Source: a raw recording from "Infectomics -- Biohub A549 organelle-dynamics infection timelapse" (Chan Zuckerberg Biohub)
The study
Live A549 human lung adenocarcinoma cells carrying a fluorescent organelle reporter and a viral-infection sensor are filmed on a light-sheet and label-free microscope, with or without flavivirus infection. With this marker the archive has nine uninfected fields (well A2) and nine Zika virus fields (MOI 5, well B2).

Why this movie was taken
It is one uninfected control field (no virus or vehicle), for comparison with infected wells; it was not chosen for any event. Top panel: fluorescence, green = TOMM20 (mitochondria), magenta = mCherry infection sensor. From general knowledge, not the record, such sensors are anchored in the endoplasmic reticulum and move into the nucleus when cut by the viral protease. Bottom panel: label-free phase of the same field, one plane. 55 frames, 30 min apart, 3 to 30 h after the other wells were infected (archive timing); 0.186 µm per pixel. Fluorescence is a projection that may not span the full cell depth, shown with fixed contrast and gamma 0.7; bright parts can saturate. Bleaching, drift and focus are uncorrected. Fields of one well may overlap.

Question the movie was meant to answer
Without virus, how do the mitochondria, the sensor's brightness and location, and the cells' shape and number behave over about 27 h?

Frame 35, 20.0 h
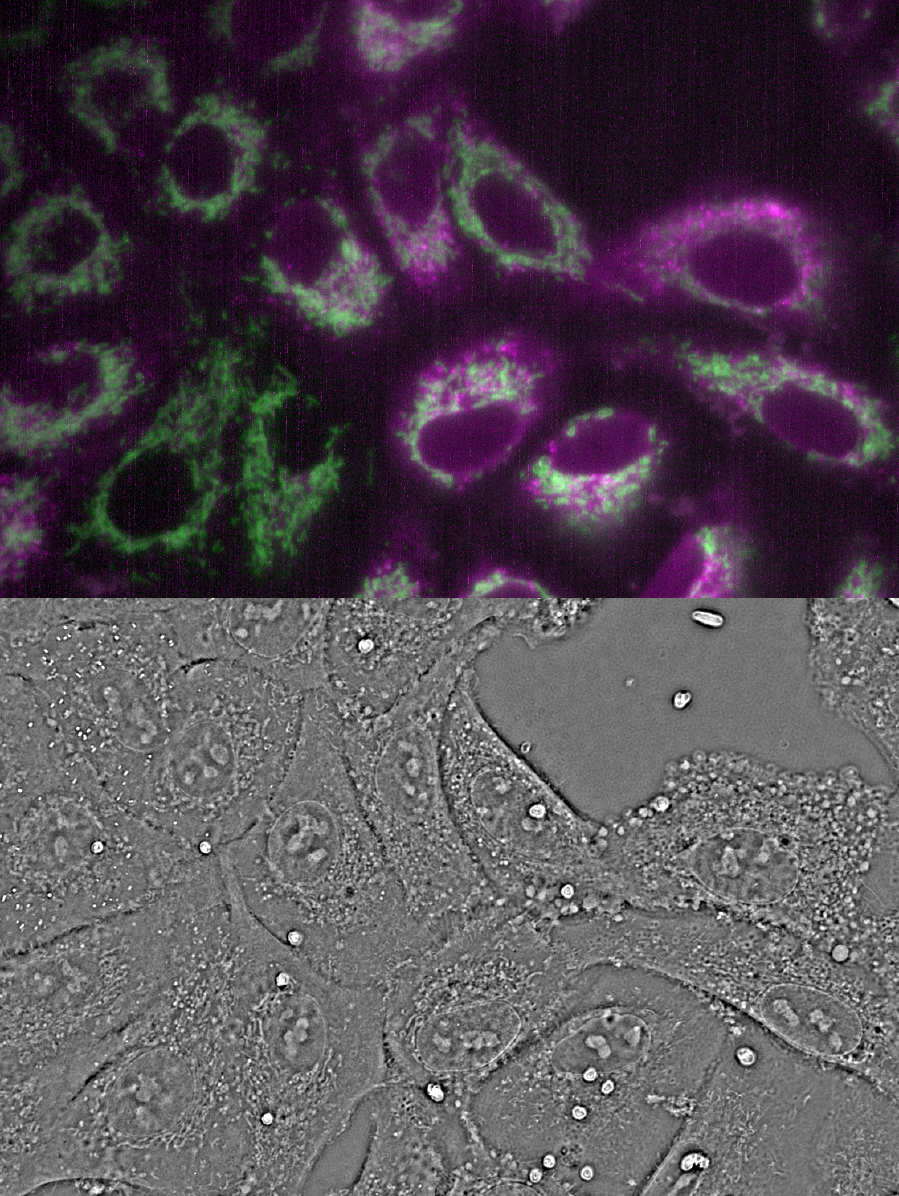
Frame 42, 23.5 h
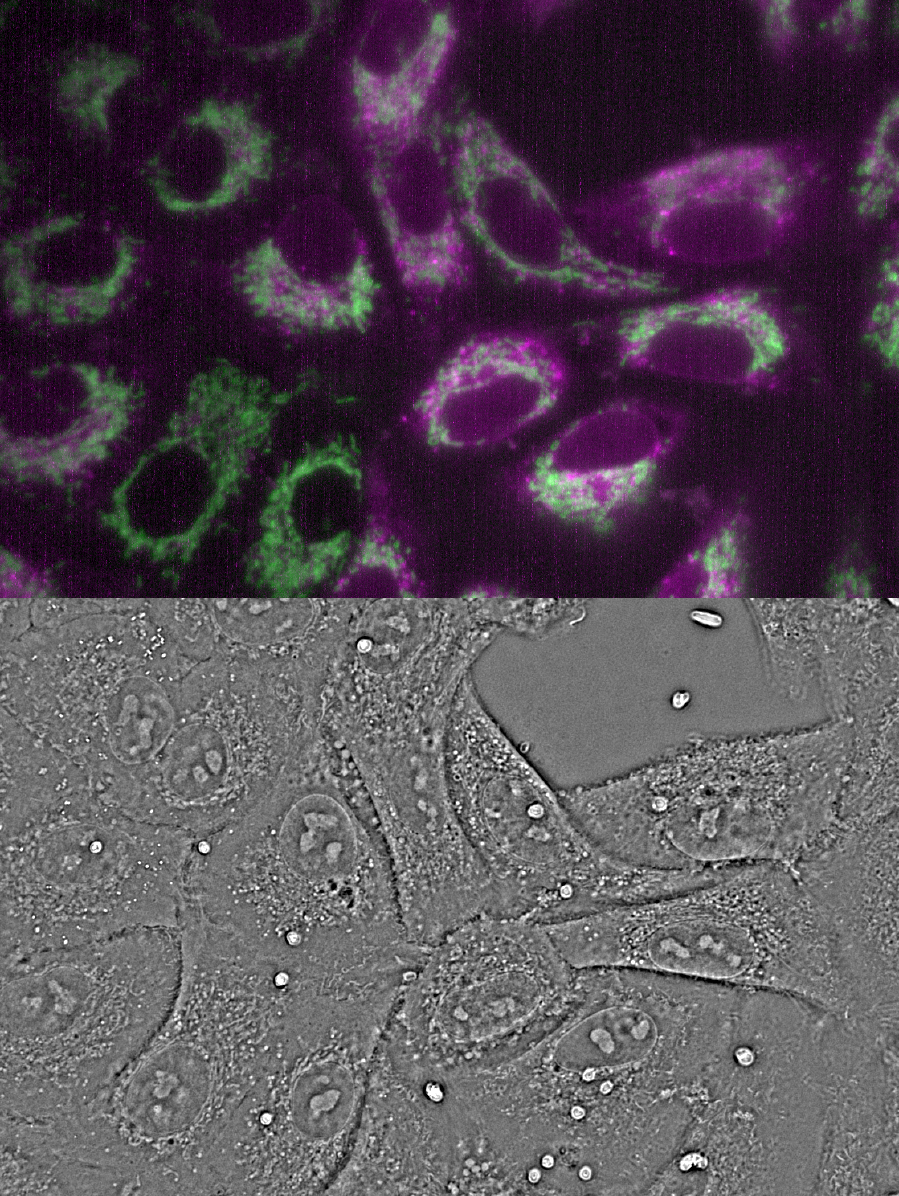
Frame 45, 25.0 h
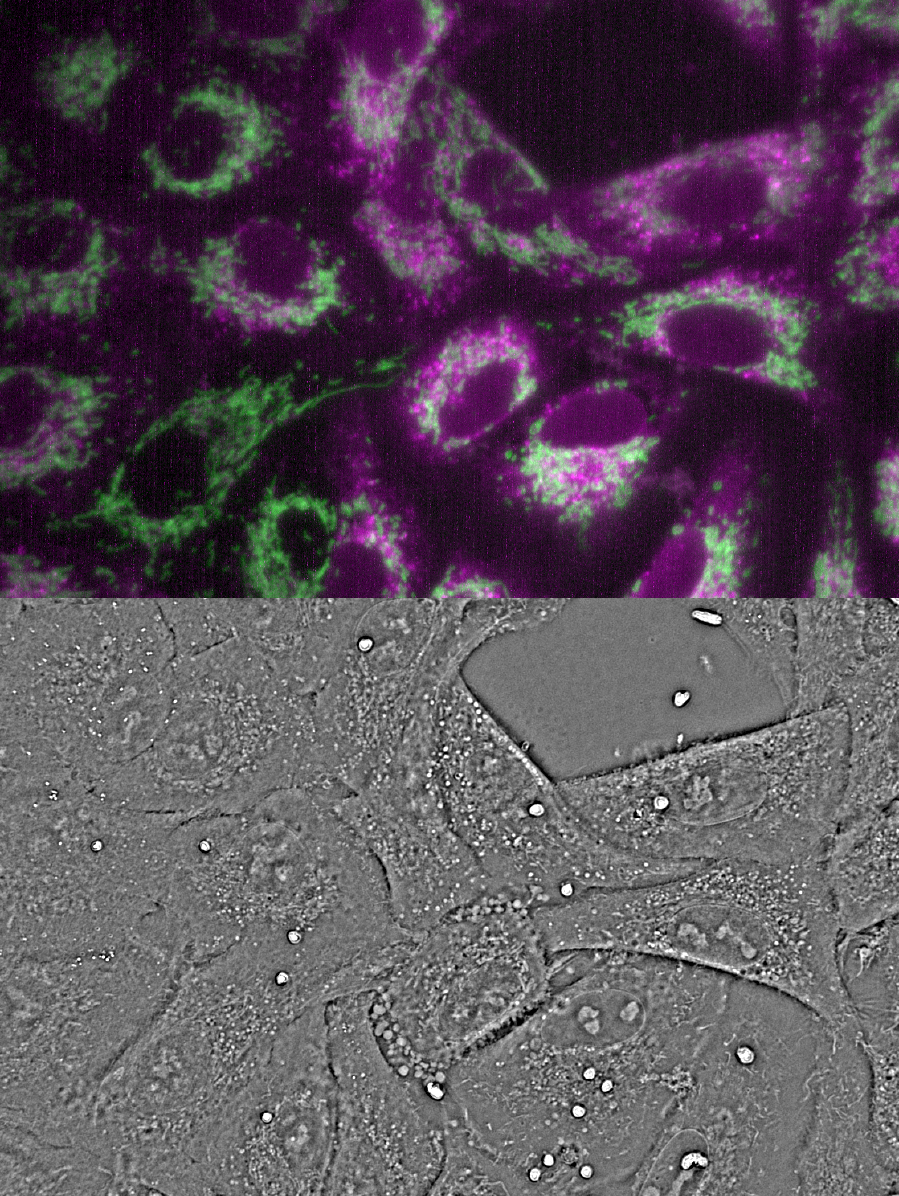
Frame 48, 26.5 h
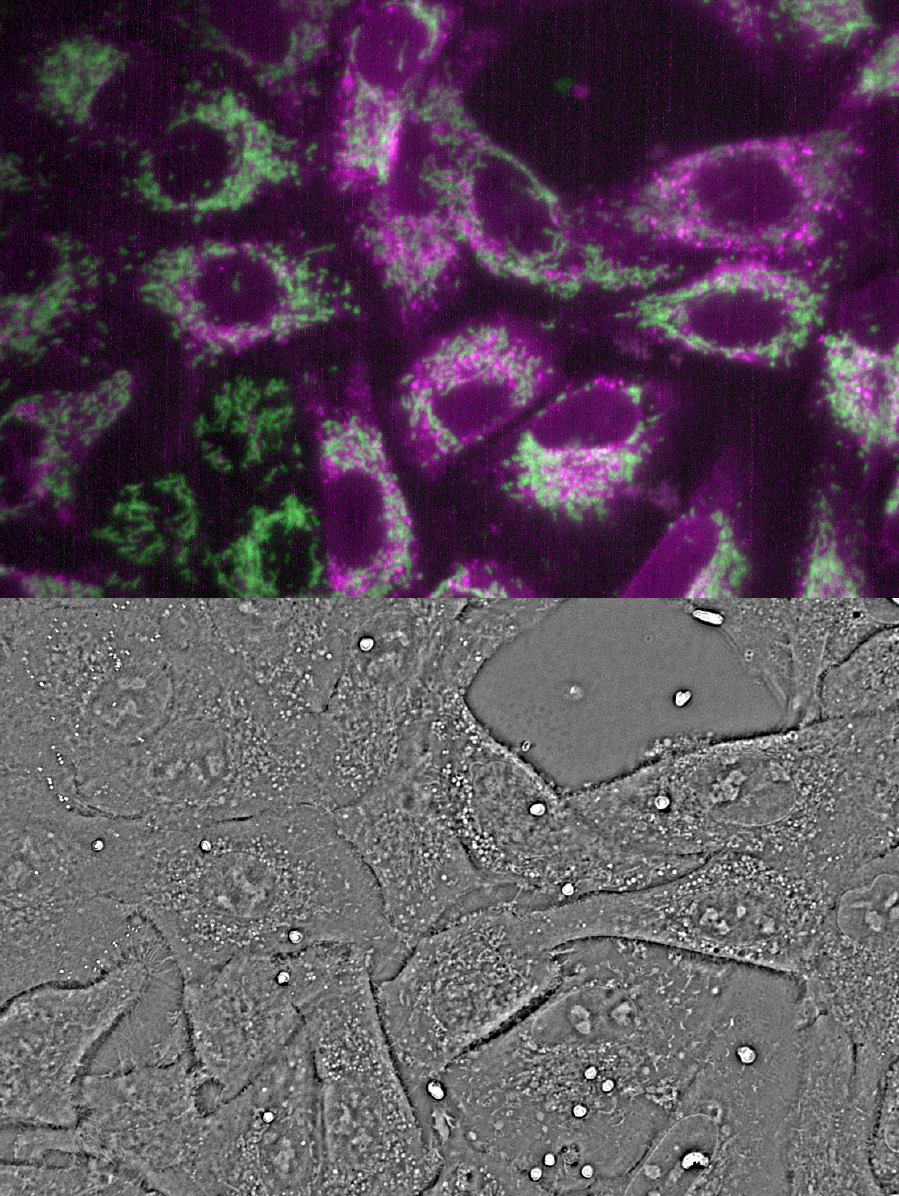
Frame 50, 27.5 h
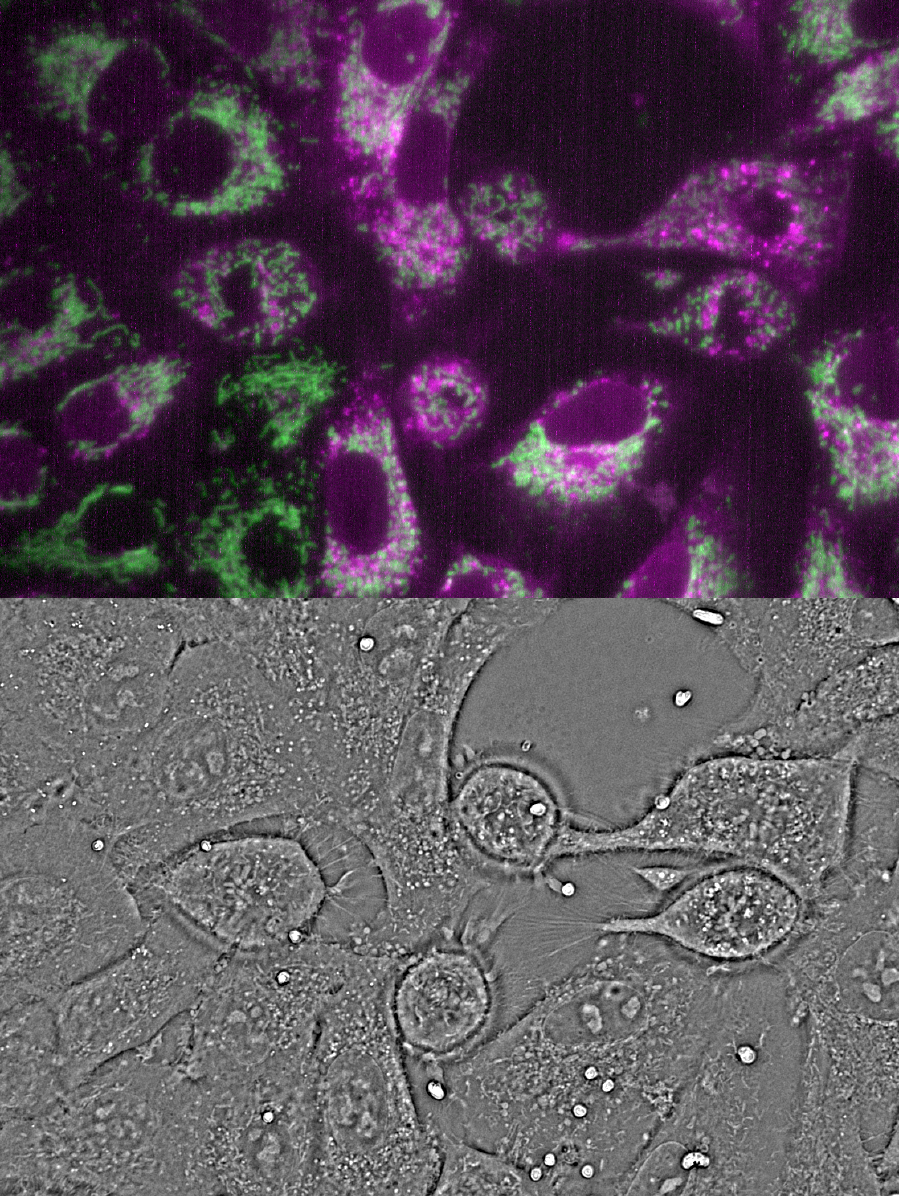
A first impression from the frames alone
A quiet period of about 8 h ends in a local burst of mitoses. Seen: no division is visible between about 17.5 and 26 h. Then the larger dark-nucleus cell, the left-margin cell and five central cells enter or probably enter mitosis between 26.0 and 27.5 h, many of them close to each other. Inference: with roughly 20 cells cycling about once a day, near one mitosis per hour would be expected, so both the gap and the burst look non-random, although the window was chosen after seeing it. Shared lineage, plating-related synchrony, local mechanical or paracrine cues, or light exposure could explain it. Sampled views of other control fields showed no comparable burst.

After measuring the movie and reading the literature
Seven cells divide together after eleven quiet hours
In one of five uninfected fields of lung cancer cells, no division was seen for about 11 hours and then seven cells entered division within about 1.5 hours; at least two of the seven appear to be sisters born 24 hours earlier, but the cause of the burst was not tested.

What could not be tested comes first: the cause. Five of the seven burst cells were born before filming, so their kinship is unknown; scoring was by one unblinded reader; the automatic detector failed; and the final zooms returned no pictures.

What is seen is firm. In 1 of 5 control fields there are six mitoses between 3.0 and 14.5 h, none seen for 11.5 h, then seven entries between 26.0 and 27.5 h. Six of seven give two daughters. The seventh, beside the open gap, remains round without a visible nucleus for at least 3 h. The quiet period is longer than the first reader wrote, and the expected rate was overstated about twofold.

With 13 events at random times, seven in 1.5 h arises in fewer than 1 in 1,000 shuffles, and such a gap in about 1 in 70. Both tests were framed after seeing the data. The other four fields reach 3 or 4 in any such span and have 2 of 57 events in the burst window, which speaks against a well-wide cause.

Lineage favours cell age in part. Two of the seven trace by eye to the daughters of the division ending in frame 1 and re-enter mitosis about 24 h later, one hour apart. All seven had gone at least about 23 h undivided, while a bright neighbour born at about 12 h does not divide. Against this, another dark-nucleus cell goes all 27 h without a division seen, and one sister pair raises the burst probability only to 0.0015; six pairs would give 0.02.

A local signal is not supported for the group: the seven are spread much as random points (67 against 73 µm, P = 0.30). Four adjoin near the gap, which leaves the idea open for them.

Could the imaging produce it? Fluorescence is a projection of limited depth and phase one plane; a cell out of that plane could be missed, and 30 min sampling can hide a short mitosis. Neither makes paired daughters in six cells, and frame statistics are steady. Cropping matters more: a field of this size holds few cells, so counts are noisy and relatives just outside are invisible.

The record has no paper. The nearest paper opened reports strong sister correlation (PMC6299096); others report kinship reaching cousins or unexplained synchrony. What is left as new is one instance. My reading is similar-aged, partly related cells coming due together with chance, 55%. Practically, mitotic counts from one control field are unreliable.

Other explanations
1. Chance alone, noticed afterwards: about 22%. P is about 0.003 after allowing for five fields, but the window and feature were picked after looking.
2. Local cue (mechanical or paracrine): about 12%. For: B3, B4, B6 and B7 lie near each other and the gap and round within 0.5 h (4 of 7). Against: all seven together are no closer than random (P = 0.30); B1, B2 and B5 lie to the left; the bright bottom-centre cell beside them does not divide. No test of the four-cell subset was made, and choosing it would be after the fact.
3. Well-wide synchrony from plating, medium or light: about 6%. Against: 0 of 4 other fields burst, 2 of 57 events in the window. Timing of plating and light dose are not in the record, so this is judged only by absence elsewhere.
4. Artefact or rounding that is not mitosis: about 3%. For: B4 (1 of 7) stays round at least 3 h without splitting. Against: 6 of 7 produce daughters and frame statistics are steady.
5. Divisions missed in the quiet period: about 2%. Against: frames 28-48 inspected. Edges, and 15.0-16.5 h at small size, are the weak points.

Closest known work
Nearest: PMC6299096 (opened at search terms). Colon cancer lineages; sister intermitotic times correlate at 0.73, cousins at 0.34; after cisplatin, unrelated cells at similar distances do not share fates as sisters do. Same: sister similarity. Differs: other cell line; the proximity test concerns fates, and no one-field burst is described in the passages read.
PMC13624361 (opened at search terms): untreated MDA-MB-468 lineages, correlated sisters, delayed first divisions, sharp experiment-specific maxima read as possible synchronisation. Same: spontaneous synchrony suspected in untreated cancer cells. Differs: whole recordings, not one field after a gap.
PMC13473582 (opened at search terms): clonal bone marrow stromal colonies more synchronous than a non-interacting model. Differs: primary cells, known clones.
PMC7018508 (opened at search terms): cycle lengths correlate to second cousins; no significant regional difference in cycle length. Differs: no burst in the passages read.
Left as new: only this single instance in A549 cells, 7 mitoses in 1.5 h after 11.5 h without one.

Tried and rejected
An automatic rounding detector from local phase contrast fired on granular flat cells in every field and did not isolate visible mitoses, so no independent machine count exists. The overlap test gave at most 0.61 between fields against 0.96 for the same frame; its control one frame later fell to 0.42, below several between-field values, so it cannot exclude small or time-shifted overlap. The last zooms returned no pictures, so the 28 h bottom-edge event, whether it is B3's sister, and a closer check of B2's identity in frames 40-51 remain open. Not done: blinded second scoring, the four unavailable control fields, a test of the four-cell subset. The first reader's expected rate of about one per hour is too high: 13-14 events in 27 h is about 0.5 per hour (other fields 9-16 each).

